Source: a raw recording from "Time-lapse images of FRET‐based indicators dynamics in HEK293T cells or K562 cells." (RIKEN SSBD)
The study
Clustered protocadherins are cell-surface adhesion proteins involved in neuronal self-recognition. Mouse protocadherins lacking the intracellular domain and carrying a FRET donor or acceptor in the ectodomain are expressed in separate HEK293T populations, which are mixed and imaged 24 h later. The collection compares original with optimized linkers, and matched with mismatched protocadherin pairs.

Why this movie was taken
It is one of several recordings of the matched γB2 pair with optimized linkers. One population carries mTurquoise2 (donor) in EC1, the other Venus (acceptor) in EC5. Live confocal (Olympus FV1000, 60x), single plane, close-up of one donor-acceptor cell contact. Two panels show the same 27.6 x 7.2 µm field: top, cyan, donor (405 nm excitation); bottom, yellow, acceptor excited directly at 515 nm, not a FRET channel. 60 frames, about 1.04 s apart, 0 to 61.4 s. Between frames 10 (9.3 s) and 11 (10.5 s) a brief full-power 515 nm pulse was aimed at an undrawn 2.8 µm circle, about 28% from the left and 35% from the top of each panel. Lightly smoothed, enlarged 3x (0.046 µm per pixel); fixed contrast per channel; no drift or fading correction. The brightest donor pixels saturate. No scale bar or clock is drawn; temperature unknown.

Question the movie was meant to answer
Does the donor signal at the targeted spot change when Venus is bleached there, compared with the rest of the contact, and how does each channel behave afterwards?

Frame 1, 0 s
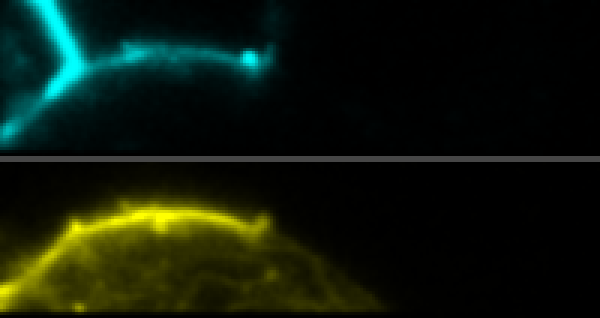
Two HEK293T populations meet here through γB2 protocadherin, a cell-surface adhesion protein. In other work, matched protocadherins bind antiparallel across the gap, EC1 against the partner's EC4, while cis pairing within each membrane builds larger assemblies. That geometry should bring mTurquoise2 on EC1 close to Venus on the partner's EC5, so excited donor passes energy to Venus and dims. Destroying Venus locally should relieve this quenching and brighten the donor there. Lacking the intracellular domain, these proteins report mainly ectodomain binding.

Before the pulse, the contact is already established: Venus lines the dome-shaped edge of the acceptor cell, and a thinner donor line follows the same arc. Venus is much stronger there than on the cell's free flank, where the donor line stops, consistent with trans-binding trapping protein at the contact. Venus inside the cell is probably protein in the secretory pathway and endosomes.

Donor is brightest in a steep line that lacks matching Venus, probably the border between two donor cells, each contributing labelled membrane. The dimmer donor arc could reflect FRET quenching, but also fewer molecules, so brightness alone cannot settle it. The target lies on the arc's Venus-rich crest, near an inward bulge that may be membrane folding or internalized protein.

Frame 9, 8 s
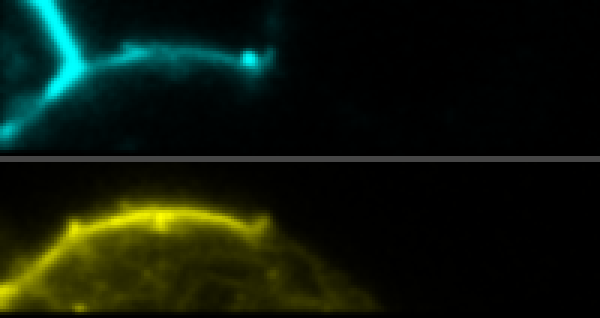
The contact between the two γB2 populations holds its shape before the pulse. The Venus arc and the thinner mTurquoise2 line keep their course, with no local change at the target. Venus is not quite steady, however: it has lost about 7% along the whole arc in 8 s, so imaging itself bleaches it slowly, while the donor line stays within about 2% of its mean. This is the baseline: repeated imaging does not make the donor jump, so a step right after the pulse could be attributed to it. Near-steady intensity does not mean the molecules are fixed, because bound and free protocadherins could exchange without changing the total.

Inside the acceptor cell, by contrast, the fine Venus-labelled threads and loops rearrange from second to second. Their net-like form and speed suggest endoplasmic reticulum carrying newly made protein, though small endosomes may contribute.

The inward bulge under the crest stays attached to the contact throughout, which favours a membrane fold or a docked structure over a freely moving endosome. The bright donor spot near the contact's far end is equally stationary.

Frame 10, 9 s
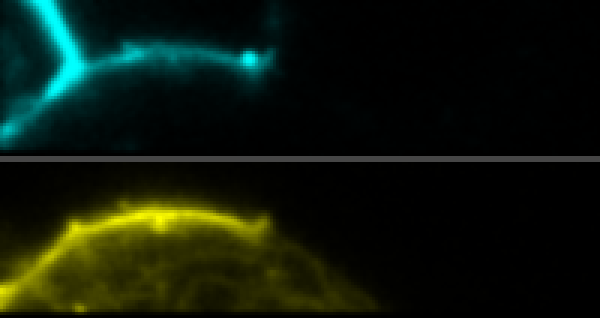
The contact is unchanged in this last frame before the pulse: the Venus arc, the inward bulge at its crest and the thinner mTurquoise2 line all keep their places. Small differences in donor brightness along the crest are no larger than frame-to-frame flicker, so this frame can serve as the reference for the bleach.

At the contact's far end, a very faint mTurquoise2 line turns away from the acceptor cell. It is probably the donor cell's own membrane continuing beyond the contact, where no Venus partner faces it. It is much dimmer than the contact arc, even though FRET could only dim the arc. This suggests that γB2 is concentrated at the contact on the donor side too, as expected if trans-binding traps it, although a membrane tilted in the optical section would also look faint.

Inside the acceptor cell, the Venus-labelled network keeps rearranging while the bound surface layer holds its shape.

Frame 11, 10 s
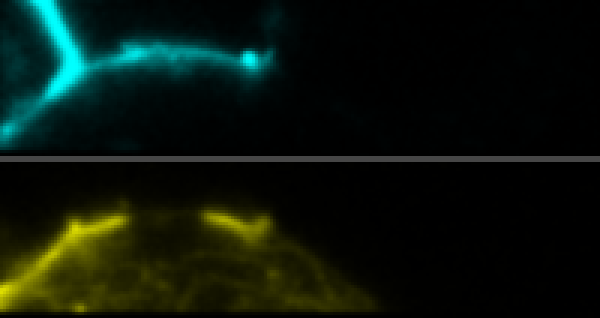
The pulse destroys Venus across about 3.7 µm of the contact's crest, leaving about an eighth of the signal, and mTurquoise2 facing that stretch brightens by about 30% in one step. This is the direction expected if γB2 partners hold the two fluorophores close enough for FRET: donors that have lost their acceptor emit the energy themselves. Donor and acceptor changes match along the arc. The donor gain is full where Venus is gone, shrinks across the gap's edges and falls to about 5% on the flanks, where Venus drops only slightly. The far-end spot and the donor-donor border show no comparable rise, although saturation could hide one there. A cyan-emitting Venus photoproduct, or direct photoactivation of the donor, remains possible; older cyan proteins brightened 10-15% after acceptor-wavelength light alone [PMC3072413].

The Venus gap has sharp edges, with arc surviving on both sides, so little surface protein moved in before this frame. That suits γB2 held by trans and cis binding, though one second is too short to prove it. The donor line remains continuous, so the contact itself is intact. The inward bulge loses nearly all its Venus too. The faint donor beneath the crest lies about half a micrometre to one side of it, so nothing shows the donor membrane following the bulge inward; it probably belongs to the acceptor cell alone. Beneath the crest, the acceptor cell's internal Venus has dimmed too, probably because the beam passed through it.

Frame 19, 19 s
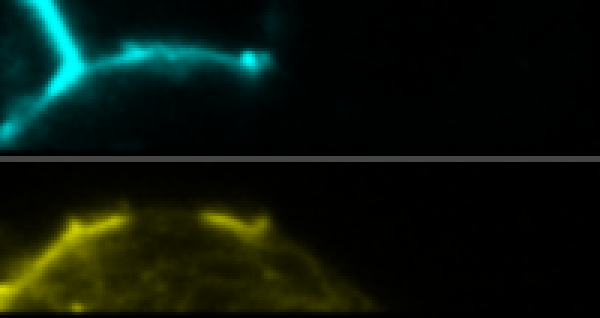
The contact keeps its γB2 in place while the acceptor cell's internal pool remixes. Nine seconds after the pulse, the Venus gap on the crest is still open, with both edges nearly as sharp and as far apart as before. Intact surface Venus has therefore barely spread in from the flanks, strengthening the case that trans and cis binding hold the protein there. The surviving flanks dim by a few per cent, at close to their pre-pulse rate, which fits bleaching by repeated imaging.

Beneath the crest, by contrast, the dimmed interior gradually evens out with its surroundings, leaving only a faint haze up to the crest. Unbleached protein probably diffuses through the endoplasmic reticulum, helped by the network's own movement. Spontaneous recovery of Venus is less likely, since the surface stays dark.

The mTurquoise2 line across the gap stays about 30% above its pre-pulse level, far beyond the 1-2% flicker, so the gain is lasting. Relief from FRET fits, because no fresh acceptors have arrived, but a stable cyan-emitting photoproduct held there would persist too.

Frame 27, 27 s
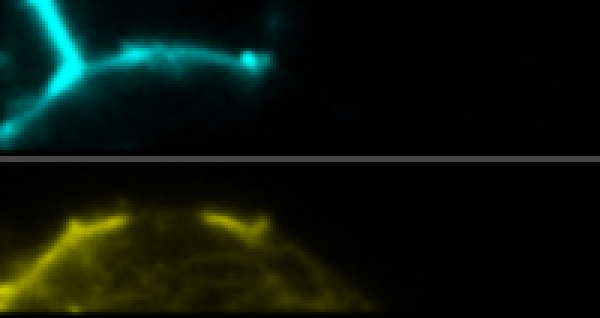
The contact keeps its bleached patch: 17 seconds after the pulse, the Venus gap on the crest is as wide as before and its edges remain sharp. In other cells, a freely diffusing membrane protein (about 0.1 µm²/s) would spread nearly 2 µm in that time, enough to blur these edges. Most γB2 here must therefore move far more slowly, as expected if trans and cis binding hold it. Any delivery to the surface from inside the cell is also too small to see.

The mTurquoise2 line across the gap holds its brightness, as expected while bleached acceptors stay in place. This says little about donor mobility, since donors moving in would find no working acceptor either.

The acceptor cell's free flank, beyond the contact, is slowly drawing in: near its base the edge now lies roughly 0.5 µm inside its starting position, and it was already moving before the pulse. The cell is probably retracting there, while its adherent edge hardly moves. Inside it, Venus-labelled threads reshape into long curved strands beneath the contact, consistent with a moving endoplasmic reticulum. A faint donor spot shifting inside the neighbouring donor cell is probably a vesicle carrying γB2.

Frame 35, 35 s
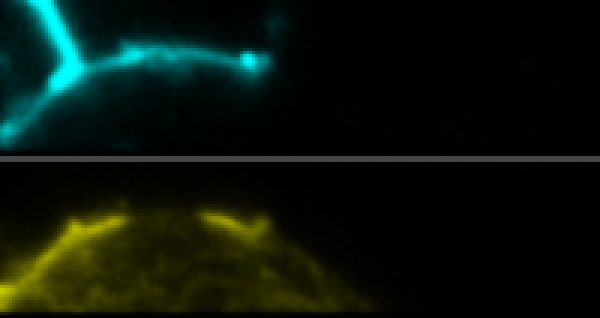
The contact's γB2 stays locked in place: 25 seconds after the pulse, both ends of the Venus gap sit within about 0.15 µm of their earlier positions and remain sharp. Added edge blurring below about 0.3 µm puts the effective diffusion of most surface γB2 under roughly 0.002 µm²/s, some fiftyfold slower than a typical free membrane protein. A small mobile fraction could still go unseen. Because these proteins lack the intracellular domain, tail anchoring to the cytoskeleton is an unlikely cause, which favours retention through the ectodomains. In HEK293 cells, the close relative γB4 without this domain packs into ordered arrays between membranes [PMC11830823].

The acceptor cell's internal strands loop and then blur into a finer mesh, yet the bare crest's surface gains no Venus. If this is endoplasmic reticulum, that fits: its protein normally reaches the surface only through the Golgi, usually over many minutes.

mTurquoise2 along the crest changes no more than its flicker, so there is no clear sign of quenching returning. Surviving Venus on the flanks keeps fading, and mTurquoise2 facing it creeps up by a few per cent, which fits slow loss of acceptors to imaging, although shifting membrane could contribute.

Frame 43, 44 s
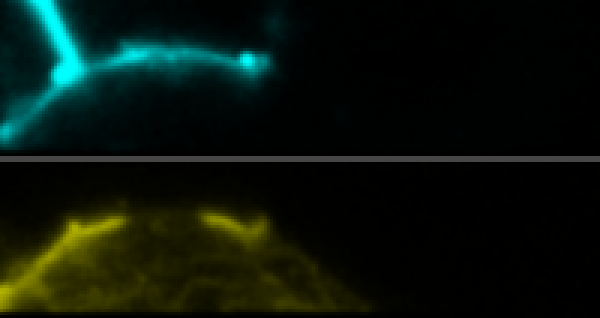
The contact still holds its γB2 34 seconds after the pulse: the surviving Venus ends in nearly the same places on both sides of the crest, and mTurquoise2 across the gap stays within its flicker. The bleached protein is probably still there, dark but bound to its partners, so the donors facing it remain without working acceptors.

The membrane itself is not rigid. Where the donor-donor border meets the acceptor cell, the mTurquoise2-rich corner becomes shorter and rounder, most clearly late in the interval, probably through local ruffling or folding; saturation hides whether its protein content changed.

The acceptor cell's Venus-labelled strands keep reshaping. Just under the bare crest, where the inward bulge used to be, a faint Venus spot has grown to more than twice its contrast just after the pulse, while the surface line above it stays dark. The spot's refilling suggests that the bulge is an internal compartment docked beneath the contact and fed from the cell's mobile pool, rather than more of the bound surface layer. Internal protein therefore comes close to the surface without visibly restoring its Venus.

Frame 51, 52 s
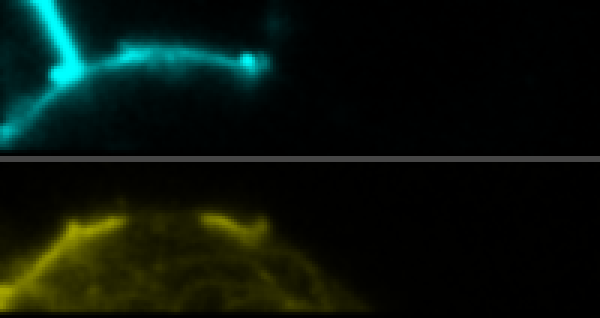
The contact's γB2 remains immobile 42 seconds after the pulse: the surviving Venus stops within about 0.2 µm of the same two places beside the bare crest, and its ends are still sharp. With the same 0.3 µm allowance for blurring, the longer wait lowers the rough ceiling on diffusion of most surface γB2 to about 0.001 µm²/s. Binding through the ectodomains probably causes this, but these frames cannot separate trans binding from cis assembly or crowding. mTurquoise2 across the crest shows no sustained fall, as expected if no working acceptors have returned.

Small changes of shape continue where the donor-donor border meets the acceptor cell: the mTurquoise2-rich corner wavers and flattens slightly, without disturbing the adjoining contact. Local membrane ruffling probably continues there.

Deep in the acceptor cell, Venus-labelled strands rearrange into nested curves around a dark pocket that has kept its place since the start. The pocket probably holds an organelle that excludes γB2, with endoplasmic reticulum wrapped around it.

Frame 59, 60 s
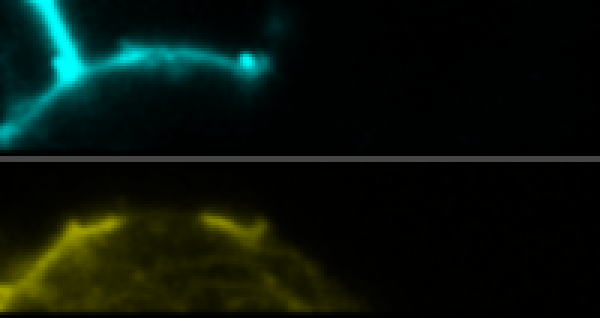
The contact still holds its γB2 50 seconds after the pulse. Surviving Venus ends in nearly the same places on either side of the bare crest, and mTurquoise2 facing the gap stays within a few per cent of its post-pulse level. Over the whole movie, the donor therefore gains about 30% at the bleached stretch and keeps that gain, while surface Venus does not visibly return. This supports FRET across the matched contact, although this recording alone cannot exclude a cyan-emitting photoproduct. On the flanks beside the gap, Venus has faded steadily and mTurquoise2 has crept up, as slow loss of acceptors would predict, although small shifts of the membrane may add to it.

Where the donor-donor border meets the acceptor cell, an mTurquoise2-rich lobe shifts back along the border and partly draws in over several seconds. It is probably a small membrane fold relaxing, and it leaves the adjoining contact in place.

The acceptor cell's free flank has now drawn in by about 1 µm near its base, while the contact has moved only 0.1 to 0.2 µm, both membranes together. Deep in the same cell, strands crowd the rim of the dark pocket but it stays open, which favours an enclosed organelle over a passing gap in the endoplasmic reticulum.

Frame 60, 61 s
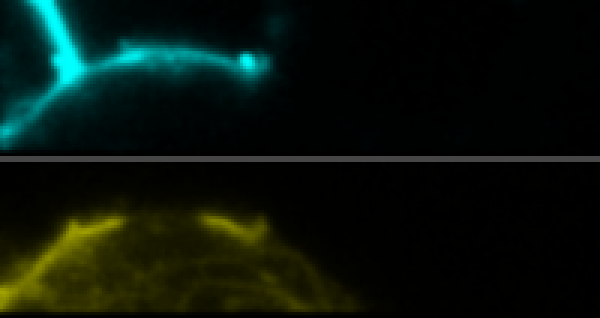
The contact's γB2 does not visibly change in this last second. Surviving Venus still ends sharply at nearly the same places beside the bare crest, 51 seconds after the pulse, and the small differences in mTurquoise2 along the arc and at the donor-donor corner are no larger than flicker. The recording therefore ends with the bleached surface acceptors unreplaced and the facing donors showing no sustained return of quenching.

Deep in the acceptor cell, Venus-labelled strands still curve around the dark pocket. A compartment that excludes γB2 for a whole minute, while the strands around it keep moving, is more likely an organelle than a chance gap in the endoplasmic reticulum.

What remains open is how much of the donor gain is FRET. Bleaching a mismatched pair, or donor and Venus cells imaged alone, would help separate FRET across the contact from a cyan-emitting photoproduct or photoactivated donor.

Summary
ΓB2 protocadherins on two HEK293T populations bind across a contact, bringing mTurquoise2 on EC1 close to Venus on the partner's EC5. Before the pulse (0–9.3 s), the contact holds its shape while imaging slowly bleaches Venus by about 7%. By 10.5 s, the pulse has erased Venus from about 3.7 µm of the crest and dimmed the acceptor cell's interior beneath it, while mTurquoise2 facing the gap brightens by about 30%.

The gap stays open with sharp ends to 61 s, so most surface γB2 barely moves, probably because trans and cis binding hold it. The interior evens out within about 9 s and keeps rearranging, as expected of endoplasmic reticulum, but does not visibly restore the surface. Surviving Venus fades on both flanks at close to its pre-pulse rate, so bleaching by repeated imaging is likelier than protein leaving. Throughout, the acceptor cell's free flank draws in, by about 0.5 µm near the contact and 1 µm near its base, while the contact shifts only 0.1–0.2 µm. From about 30 s, and most clearly after 40 s, the donor-rich corner where two donor cells meet the acceptor cell changes shape, yet the contact remains intact.

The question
Largely answered for this spot. mTurquoise2 at the crest steps up by about 30% between 9.3 and 10.5 s, against 1–2% flicker, as Venus there falls to about an eighth. The gain follows the local loss of Venus: it is full inside the gap and about 5% on the unsaturated flanks. The far-end spot and donor-donor border show no comparable rise, but saturation weakens them as references. The gain persists to 61 s and surface Venus does not refill. On the flanks beside the gap, Venus fades and the donor creeps up, by roughly 8–17% in all, which fits slow loss of acceptors, although membrane shifts may contribute. This supports FRET between partners on opposing cells, with an apparent efficiency near 23%.

Three other optimized-linker recordings step up by roughly 40–50%, but two with the original linkers by only about 15% for a similar loss of Venus. That dependence on linkers argues against a Venus photoproduct, or photoactivated donor (10–15% in older cyan proteins [PMC3072413]), explaining the whole gain, although expression also differs between cells. Matched recordings alone cannot show specificity.

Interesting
1. γB2 without its intracellular domain hardly moves at the contact for 51 s, with effective diffusion of most protein under about 0.001 µm²/s. Ectodomain binding may be enough to hold it; γB4 without this domain forms ordered arrays between HEK293 cells [PMC11830823]. I am confident of the immobility, less so of the cause. Bleaching free membrane, trans- or cis-binding mutants, and contacts after calcium removal would separate binding from crowding.

2. The inward bulge under the crest loses its Venus in the pulse, then a faint Venus spot slowly grows at the same site while the surface stays dark. It reaches only about a sixth of the bulge's earlier contrast. The bulge may be a docked internal compartment exchanging with the cell's mobile pool; donor does not concentrate there, so a fold of both membranes is less likely. I am confident of the regrowth, unsure of the identity. Markers for endoplasmic reticulum and endosomes, and three-dimensional imaging, would test it.

3. The acceptor cell's free flank draws in while its adherent edge stays nearly fixed, and the donor-rich corner extends and partly withdraws a lobe. Cortical actin may move membrane here even though γB2 lacks its own tail, with the contact resisting. The movements are clear, though a tilting edge could mimic part of the flank's retraction; their cause is uncertain. Imaging actin and inhibiting its assembly or myosin would test this.

